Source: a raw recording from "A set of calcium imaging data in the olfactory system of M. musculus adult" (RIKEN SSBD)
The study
In vivo two-photon GCaMP imaging at several stages of the adult mouse olfactory system, comparing activity during nasal airflow (natural breathing, artificial sniffing or continuous flow) and during odors at several dilutions.

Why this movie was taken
It is one trial of a series combining guaiacol or acetophenone with periodic or continuous airflow. This one is labelled acetophenone 1:100, continuous airflow in place of sniff pulses; the odor itself may be pulsed. The signal is thought to come from mitral/tufted cell dendrites in glomeruli (inferred; GCaMP variant not recorded). Both panels show the same 509 x 24 µm strip, 0.66 µm per pixel. Top: fluorescence in gray, lightly smoothed. Bottom: dF/F against the mean of 47-52 s, 4 µm blur: black no change, red +30%, yellow +80%, white +150% or more, blue -25%, cyan -50%. Frames are 0.106 s apart, each the mean of 3 scans, covering 47.0 to 68.8 s of a 76 s recording. Odor times are not recorded; onset near 54 s is inferred from sampled trials of the series. No motion or bleaching correction; detector offset not subtracted. Not chosen for what it shows, so it may be uneventful.

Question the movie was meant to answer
Does fluorescence in this strip change around odor delivery under continuous airflow and, if so, where, when and in which direction?

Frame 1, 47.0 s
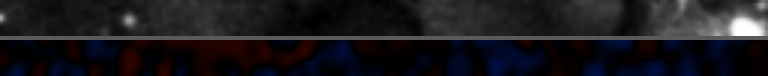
The strip crosses what are probably several glomeruli on the surface of the olfactory bulb. Each glomerulus is a ball of neuropil where axons of sensory neurons sharing one odorant receptor excite the dendritic tufts of mitral and tufted cells, while periglomerular and short-axon cells inhibit that exchange. Calcium entering the active dendrites brightens GCaMP, so fluorescence follows activity with some lag. From other work, sniffing normally packages this input into bursts, partly because sensory neurons of about half of all glomeruli also respond to airflow (reviewed in PMC13116878). Continuous flow removes that rhythm but may leave steady mechanical drive, so the trial asks how acetophenone adds to or takes from an unpatterned background.

For now the dendrites appear to be at rest. This moment lies inside the baseline window, and dF/F shows only weak, mixed patches of both signs, as expected from photon noise and spontaneous activity. Dim, diffuse neuropil is interrupted by darker gaps, probably blood vessels, tissue between glomeruli or glomeruli quiet at rest; in guaiacol trials of the same strip, part of the widest dark stretch lights up strongly. The small bright spots and the intense body near the right end may be strongly labelled somata or dendrites; their brightness reflects indicator content as well as calcium, and they show no clear change.

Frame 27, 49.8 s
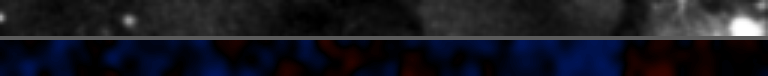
The glomeruli remain in their unstimulated state: activity flickers, but no part of the strip settles into a rise or fall. The neuropil left of centre rises by about 8% twice, near 47.5 and 48.0 s, dips about as far after each rise, and is slightly below baseline now, so these were passing fluctuations. Neuropil right of centre also rises and falls at different moments, and the part beside the dark gap is now weakly below its mean while tissue beyond the gap is slightly above.

These patches span tens of micrometres, much wider than the blur. The two halves of one patch rise and fall together while neighbouring patches do so only weakly or not at all, which neither photon noise nor movement of the whole tissue explains well. Probably many dendrites in one tuft share spontaneous receptor-neuron input or local inhibition. The weak dips need not mean inhibition, since the baseline itself averages over such fluctuations. An odor response would have to be larger or outlast this sub-second flicker.

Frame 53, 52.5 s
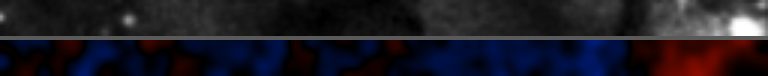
The neuropil beyond the dark gap, beside the intense body, has begun a more lasting rise than anything seen so far. It sits near baseline at 50.2 s, is weakly raised from 50.7 to 51.6 s, then climbs to about +10 to +15% by 52.1 to 52.3 s, nearer +20% in its core, and is still raised at 52.5 s. Its dendrites are probably accumulating calcium from repeated firing or synaptic input. The rise is broad, stops at the gap and spares most of the intense body, and the fine processes stay in place, so brain motion is an unlikely cause. It precedes the inferred odor onset near 54 s. Spontaneous or airflow-driven input is therefore plausible; in a periodic-airflow trial of the same strip, this glomerulus follows the air pulses more strongly than any other before the odor comes.

Across the gap, the neuropil still only fluctuates: below its mean at 50.7 s, above it at 51.6 s, below again by 52.1 s. Its present dip invites a lateral-inhibition reading, but a comparable dip at 50.7 s came before its neighbour's main rise, so the two need not be linked.

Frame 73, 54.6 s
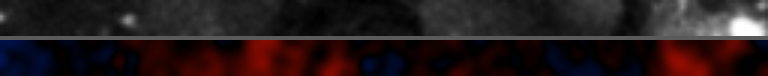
The glomerulus beyond the dark gap keeps its dendritic calcium raised for the whole two seconds. Its dF/F stays near +15%, reaching about +20 to +25% in the core of the neuropil around 53.6 to 54.5 s, and is slightly weaker now. GCaMP signals usually decay within about a second, so the tuft is probably still receiving input or firing rather than just clearing one burst. No step appears near 54 s, so nothing here marks an odor onset; tonic airflow-driven or spontaneous drive remains plausible, and an earlier odor arrival is not excluded.

Across the gap, the neuropil dips most at 53.2 s, recovers, dips again at 53.9 s and is near baseline now. Because it recovers while its neighbour stays active, steady lateral inhibition from that glomerulus is an unlikely explanation.

Left of centre, the neuropil brightens at 53.6 s, loses that by 53.9 s, and has brightened again over a broader area now. This could be the first odor-driven input, but so far it resembles the earlier brief fluctuations.

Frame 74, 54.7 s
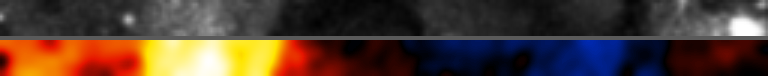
The glomerulus left of centre has abruptly become strongly active, almost certainly the trial's first odor response. Within one 0.1 s frame, its dF/F climbs from near baseline to about +80% or more across its width and near +150% in its core. The active zone is about 90 µm wide with fairly sharp edges, as expected of one glomerulus or two close neighbours. Its receptor neurons are probably firing together as acetophenone arrives, releasing glutamate that depolarizes the shared tuft. In guaiacol trials of the same strip the first responses come within 0.2 s of this moment, as a fixed delivery time would predict. Neuropil on its left also rises, to roughly +40 to +50%, probably a second glomerulus that is still climbing.

Meanwhile, neuropil beside the gap drops about 10% below baseline, the tissue nearer the centre hardly changes, and the glomerulus beyond the gap loses most of its earlier rise. Short-axon and periglomerular cells could be spreading inhibition, or tonic input could be lost, but earlier dips were similar, so these decreases must persist to be convincing. The bright spots stay put, making lateral motion an unlikely cause.

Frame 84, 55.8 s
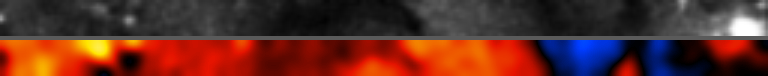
The acetophenone response now involves several glomeruli, each with its own time course, plus a patch of lasting suppression. The glomerulus left of centre stays near or above +150% until 55.0 s, then declines to roughly +30%. The far-left neuropil and the neuropil just right of centre, which jumps to about +80%, are both strong by 54.9 to 55.0 s, weak at 55.3 s and strong again by 55.6 s, when the far left exceeds +150%. In two guaiacol trials under continuous flow, the far-left glomerulus peaks at nearly the same times, so pulsed odor on the trial's clock is likelier than free breathing. Receptor adaptation or feedback inhibition may curb the first glomerulus. Dim neuropil in the dark stretch between them responds mainly to the first pulse, peaking near +70% at 55.1 s.

The responding neuropil right of centre ends sharply against the dimmer neuropil beside the gap, probably a separate glomerulus. There dF/F stays about 10 to 20% below baseline throughout, unlike the earlier brief dips. Lateral inhibition through short-axon and periglomerular cells, or loss of tonic receptor input, could explain this. Fine processes near the gap stay put, arguing against lateral motion.

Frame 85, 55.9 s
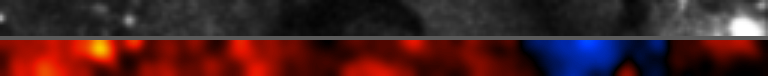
The excited glomeruli are losing dendritic calcium together, as though a second pulse of input has just ended. In one frame, the neuropil right of centre drops from about +40% to roughly +10%. The far-left glomerulus falls to around +30%, apart from one small, stronger body that first lit up with this burst, and the glomerulus left of centre also weakens slightly.

With peaks near 55.0 and 55.6 s, this second fall hints at a cycle of about 0.6 s in the far-left and right-of-centre neuropil. That matches the 0.6 s artificial sniff used elsewhere in the series, as expected if the odor is pulsed at the same rate. The tissue does not shift by more than about half a micrometre and the intense body stays steady, so a real and rapid end of calcium entry is likelier than movement.

Beside the gap, the neuropil stays suppressed as its neighbour's calcium falls. Its suppression therefore does not follow that glomerulus moment by moment, although slow inhibition or GCaMP lag could hide such a link. Loss of tonic receptor input remains equally possible.

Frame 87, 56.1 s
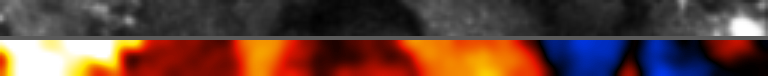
The olfactory bulb receives a third burst of excitation, but its glomeruli do not fire in unison. At 56.0 s the far-left glomerulus jumps to about +120 to +150%, while a band 25 to 30 µm wide left of centre reaches roughly +80%. The neuropil right of centre stays weak at that moment and climbs to about +50 to +60% only at 56.1 s, as the narrow band begins to fade. With earlier peaks near 55.0 and 55.6 s, this strengthens the case for a cycle of about 0.6 s, most simply odor pulses. The lag probably reflects differences in receptor sensitivity, odor arrival or local inhibition, and argues against whole-field movement as the main cause.

Only the narrow band rises strongly left of centre; adjacent neuropil stays near +20%, so the 90 µm zone that responded first probably contains two glomeruli.

Beside the gap, suppression persists through the burst. Beyond it, neuropil next to the intense body also dips by about 10%. It did so during the first two bursts and recovered to baseline at 55.9 s, so this decrease comes with the bursts.

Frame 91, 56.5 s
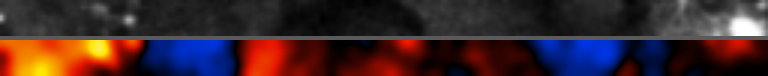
The third burst is ending and a fourth has probably begun, with the glomeruli keeping their order. Neuropil right of centre peaks last, near +80% at 56.2 s, and is close to baseline by 56.5 s. By then the narrow band left of centre, silent at 56.4 s, has jumped back to about +35%, and the far-left glomerulus is rising slightly again. The roughly 0.6 s cycle and repeated lag on the right support rhythmic input, as from odor pulses reaching every glomerulus together but driving each with its own delay.

The broader neuropil left of the band falls from about +15% through baseline to near -15%, lower in its core, and stays there as the band rises. These opposite changes make two glomeruli more likely than one. Receptor adaptation, feedback inhibition or lateral inhibition could end its early excitation; its fluctuating baseline may exaggerate the dip.

Beside the gap, suppression persists, but next to the intense body the dip again shrinks to baseline as the burst ends.

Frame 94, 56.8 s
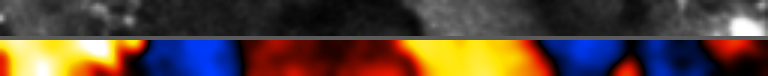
The fourth burst is now in full swing, and the glomeruli again respond in sequence. The far-left glomerulus jumps to about +140% at 56.6 s, when the narrow band peaks near +60 to +70%. Neuropil right of centre climbs more slowly, from about +30% then to roughly +80% at 56.8 s, while the band fades toward +15%. This repeats the previous burst's order about 0.6 s later, so the roughly 0.2 s lag is probably a stable property of each glomerulus's input or local inhibition. In other work, mitral and tufted cells likewise respond to one inhalation of odor with widely varied latencies that sensory input alone does not explain (PMC6597857).

The broad neuropil left of the band, among the first responders, now stays about 10 to 20% below baseline and deepens through the burst. Fading odor drive alone should return it to baseline, so inhibition or lost tonic input is likelier.

Suppression beside the gap persists. Next to the intense body the dip returns as right-of-centre neuropil rises, perhaps through burst-locked lateral inhibition.

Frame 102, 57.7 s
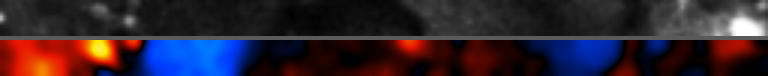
The olfactory bulb has completed a fifth burst of excitation, and its glomeruli are now adapting differently. The far-left glomerulus returns to about +140% at 57.3 to 57.4 s. The narrow band again leads, at about +45% by 57.2 to 57.3 s, and the neuropil right of centre again lags, reaching roughly +70% at 57.4 s. All are quiet or falling by 57.7 s.

The band's peaks have shrunk over three bursts, and it again dips slightly below baseline afterward. Since the far-left glomerulus does not weaken, fading odor supply is an unlikely cause; receptor adaptation or growing local inhibition in the band fits better.

The broad neuropil left of the band sinks further, to about -30%, so its suppression is deepening. Beside the gap, suppression persists. It is slightly deeper as the right-of-centre burst ends, but by no more than this tissue's ordinary flicker, so burst-locked lateral inhibition there is not supported.

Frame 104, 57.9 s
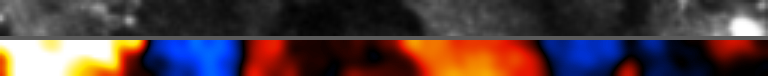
The glomeruli receive a sixth burst of excitation about 0.6 s after the fifth, in the same order. By 57.8 s the far-left glomerulus has jumped to about +120 to +150%, while the narrow band rises from near baseline to roughly +40%. The neuropil right of centre is still mostly weak then, and reaches about +45 to +55% only at 57.9 s, as the band fades toward +25%. This lag has now recurred often enough that a fixed difference in receptor input or local circuitry is its likely source.

The band's peak is about as high as last time, which alone cannot show whether its decline is stopping.

The broad neuropil beside the band stays suppressed through the burst with a sharp border between excitation and suppression, strengthening the case for two glomeruli. It eases from about -30% to near -20% as its neighbours fire, so it may still receive a little of the pulsed drive, or stray light from them. Suppression beside the gap also persists but does not clearly deepen as its neighbour rises, so burst-locked lateral inhibition gains no support here.

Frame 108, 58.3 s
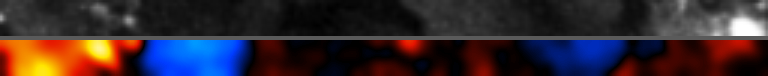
The sixth burst ends in sequence, and a seventh may be starting. The narrow band switches off first, fading at 58.0 s and dipping to about -10% at 58.2 s, while the neuropil right of centre peaks near +70% at 58.0 s and is back at baseline by 58.3 s. By then the band has recovered to slightly above baseline and the far-left glomerulus rises a little, from a trough still near +40%. Its dendrites probably keep some drive or uncleared calcium between bursts, whereas the right-of-centre tuft resets fully.

That reset takes only about 0.3 s and recurs each cycle, so the indicator follows sub-second changes. The intense body does not flicker with the bursts, so axial movement probably adds little.

The broad neuropil beside the band deepens slightly to about -30%, and further in its core, as excitation wanes, favouring slow inhibition or lost tonic input over inhibition locked to each burst. Suppression beside the gap holds. Next to the intense body, the weak dip disappears as the right-of-centre burst ends, compatible with burst-locked lateral inhibition there, or with tonic input withdrawn during each odor pulse.

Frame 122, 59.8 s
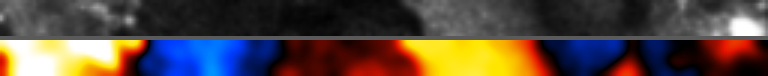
The olfactory bulb keeps cycling through a seventh and an eighth burst and is now in a ninth, but the narrow band has almost dropped out. When the far-left glomerulus is near +140%, at 58.5 and 59.1 s, the band reaches only about +10 to +15%, and it sinks to roughly -10 to -15% at 58.9, 59.3 and 59.8 s. Undiminished drive to the far-left and right-of-centre tufts points to receptor adaptation or inhibition specific to the band, not odor loss.

The right-of-centre tuft still lags: it climbs from about +40% at 59.1 s to +70% at 59.2 s and holds there as the far-left signal falls.

The broad neuropil beside the band goes on deepening, but slowly, to about -32% between bursts and -25% at their peaks. Beside the gap, suppression persists but eases slightly. Next to the intense body, a small dip still comes with each burst, near 58.5, 59.3 and 59.8 s, and vanishes at 59.6 s. It now rides on a slowly recovering level, so it barely falls below baseline. Burst-locked lateral inhibition, or direct loss of tonic input during each pulse, would fit.

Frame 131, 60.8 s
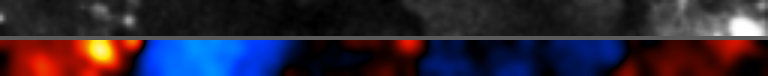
The olfactory bulb finishes its ninth burst, produces a tenth, and then falls into its deepest lull since the response began. From the trough at 60.0 to 60.1 s the far-left tuft recovers first, to about +140% by 60.2 s, when the right-of-centre tuft is only near +35%; the latter peaks near +80% at 60.4 to 60.5 s. By 60.8 s it lies slightly below baseline, while the far-left tuft is mostly near +25%. Post-burst inhibition, a longer pause in input or odor offset could explain this; the next burst would be due about now, so it is too early to choose.

The narrow band now stays below baseline even at the tenth burst's peak and sinks to about -20% by 60.8 s, so it has passed from excitation into suppression like its broad neighbour. Fading receptor drive alone would not push it below rest, making delayed inhibition or lost tonic input likelier.

Beside the gap, suppression continues without following the bursts, so inhibition locked to its active neighbour is not supported there.

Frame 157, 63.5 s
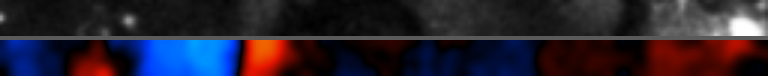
The glomerular bursts have stopped, so acetophenone delivery probably ended around 60.4 to 60.8 s. Ten bursts 0.6 s apart fit a 6 s train of odor pulses, and the guaiacol trials under continuous flow also show ten. The far-left tuft reaches baseline by 61.2 s and then lies slightly below it. One small body at its edge clears more slowly, over about a second, while a separate structure across the strip from it stays near +20%. Right of centre, only weak fluctuations remain.

Suppression lifts unevenly. Beside the gap, neuropil returns near baseline by 61.2 s, tying its suppression to the odor, and beyond the gap calcium rises to about +15% as the bursts end. The narrow band also escapes suppression by 61.7 s, then rises steadily to about +40% by 63.1 s and holds near there, without bursts. This is an off-response, probably disinhibition, intrinsic rebound or recovered airflow-driven input. Its broad neighbour stays near -35%, deeper in its core, up to their sharp border, strengthening the two-glomeruli reading. That suppression outlasts the visible excitation, so lasting receptor adaptation or loss of tonic input fits better than inhibition from the active glomeruli.

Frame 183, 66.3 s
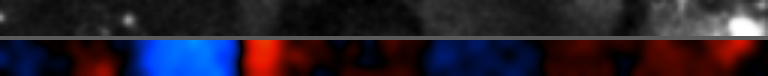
The glomeruli have entered a slow aftermath: no bursts return, but acetophenone's after-effects persist side by side. The narrow band's off-response wavers instead of growing, is highest at about +40 to +50% around 64.5 to 65.3 s and eases to roughly +30% by 65.8 to 66.3 s. Lasting over three seconds, it is too prolonged for a brief post-inhibitory rebound; sustained disinhibition or renewed tonic, perhaps airflow-driven input is likelier. In other work, mouse glomeruli also show off-responses that oppose their odor responses and outlast the odor, attributed to release from odor-evoked inhibition (PMC13066794).

The broad neighbour remains suppressed more than five seconds after the bursts ended, but has begun a slow recovery, from about -35% to about -29%. Receptor neurons that stay adapted and no longer supply its tonic drive could explain this; slow inhibition remains possible. Stationary bright spots argue against tissue drift.

The far-left structure that stayed raised weakens only gradually, so it is probably still active at a low level. Beyond the gap, a weak rise persists without bursts, again suggesting tonic drive. Right-of-centre neuropil only flickers.

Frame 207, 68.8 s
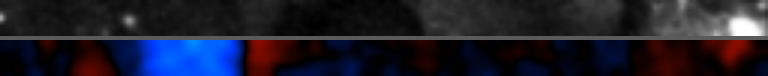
The narrow band's off-response is now clearly dying away, while its broad neighbour stays suppressed. The band's dendritic calcium falls gradually from about +25 to +30% at 66.7 s to roughly +12 to +15% at 68.8 s, too slowly to be mere clearance by an indicator that reset within 0.3 s between bursts. Its extra drive is probably being withdrawn, or local inhibition is returning.

The broad neuropil is still near -27%, and about -30% in its core, eight seconds after the bursts ended. It has been recovering by only about 1% per second, so a return to rest would take tens of seconds. Bleaching would not spare the adjacent tissue so sharply or reverse. Because the band fades while its neighbour remains largely silent, release from that neighbour's inhibition alone does not explain the off-response. Persistent receptor adaptation or lost tonic input remains the likelier cause of the suppression, and in other work glomerular habituation to a 30 s odor was traced to the receptor neurons and took minutes to recover (PMC4585128), though this movie cannot exclude slow inhibition.

Right of centre and beside the gap, a weak dip near 66.9 s passes within half a second, so that tissue is only flickering. Beyond the gap, the weak rise fades slowly, probably tonic activity subsiding.

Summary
In each olfactory bulb glomerulus, sensory axons sharing one receptor excite mitral/tufted dendrites while local interneurons restrain them. From 47 to 54.6 s the tufts show mostly spontaneous flicker, plus a weak rise of over two seconds beyond the dark gap. At 54.7 s neuropil left of centre abruptly becomes active, presumably as acetophenone arrives. Far-left and right-of-centre tufts follow, giving ten bursts 0.6 s apart until about 60.4 s, the right-of-centre tuft usually peaking 0.1 to 0.2 s later.

The first responder soon divides into two probable glomeruli. Its broad part turns from excitation to suppression by 56.5 s, is deepest near -35% around 61.5 s, and has recovered only to about -27% at 68.8 s. Its narrow part bursts ever more weakly, falls below baseline, then shows a slow off-response from 61.7 s, highest near 64.5 to 65.3 s and fading by 68.8 s. Neuropil beside the gap stays suppressed only while the bursts last. Odor thus leaves each glomerulus with its own sequence of drive, adaptation and inhibition.

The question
Yes: dendritic fluorescence changes strongly, in both directions. Excitation begins at 54.7 s left of centre, then dominates the far-left (about +150%, the top of the scale) and right-of-centre (about +80%) tufts, as at 56.8 and 59.8 s. Suppression affects neuropil beside the gap (about -10 to -20%, until about 61 s) and the broad neuropil left of centre (through 68.8 s); the narrow band rises after the bursts.

The movie answers where, when and in which direction clearly, but the link to acetophenone only partly. Odor times are unrecorded and this is one trial without a no-odor control. Guaiacol trials of the same strip begin within 0.2 s of the same time but engage a partly different set of glomeruli, which supports an odor-specific response. An uncorrected detector offset makes the percentages approximate.

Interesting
1. Bursts persist under nominally continuous airflow. Pulsed odor is the likely pacemaker: there is no such rhythm before or after the bursts, and two guaiacol trials under continuous flow show ten bursts at the same interval and nearly the same times, which free breathing would not do. The right-of-centre lag then reflects receptor or circuit kinetics. I am confident of the rhythm and fairly confident of its source. Record odor concentration and respiration, and shift the pulse times.

2. The broad neuropil switches from excitation to suppression lasting at least 12 s, about eight beyond the last burst, with a slow recovery of about 1% per second. Receptor adaptation that removes tonic input seems likelier than slow inhibition. I am confident of the decrease, unsure of the mechanism; slow local focal change is unlikely given the sharp border and stationary spots. Image receptor-axon calcium or glutamate release alongside the dendrites, block GABA receptors, and follow recovery for minutes.

3. The narrow band passes from bursts through suppression to a seven-second off-response. Disinhibition or recovering airflow-driven input could cause it, and it could signal odor offset, as proposed for opposed off-responses in other mouse glomeruli (PMC13066794). I am moderately sure it is odor-related; the guaiacol trials show no such rise here. Repeat trials with varied odor duration, and stop airflow after offset.

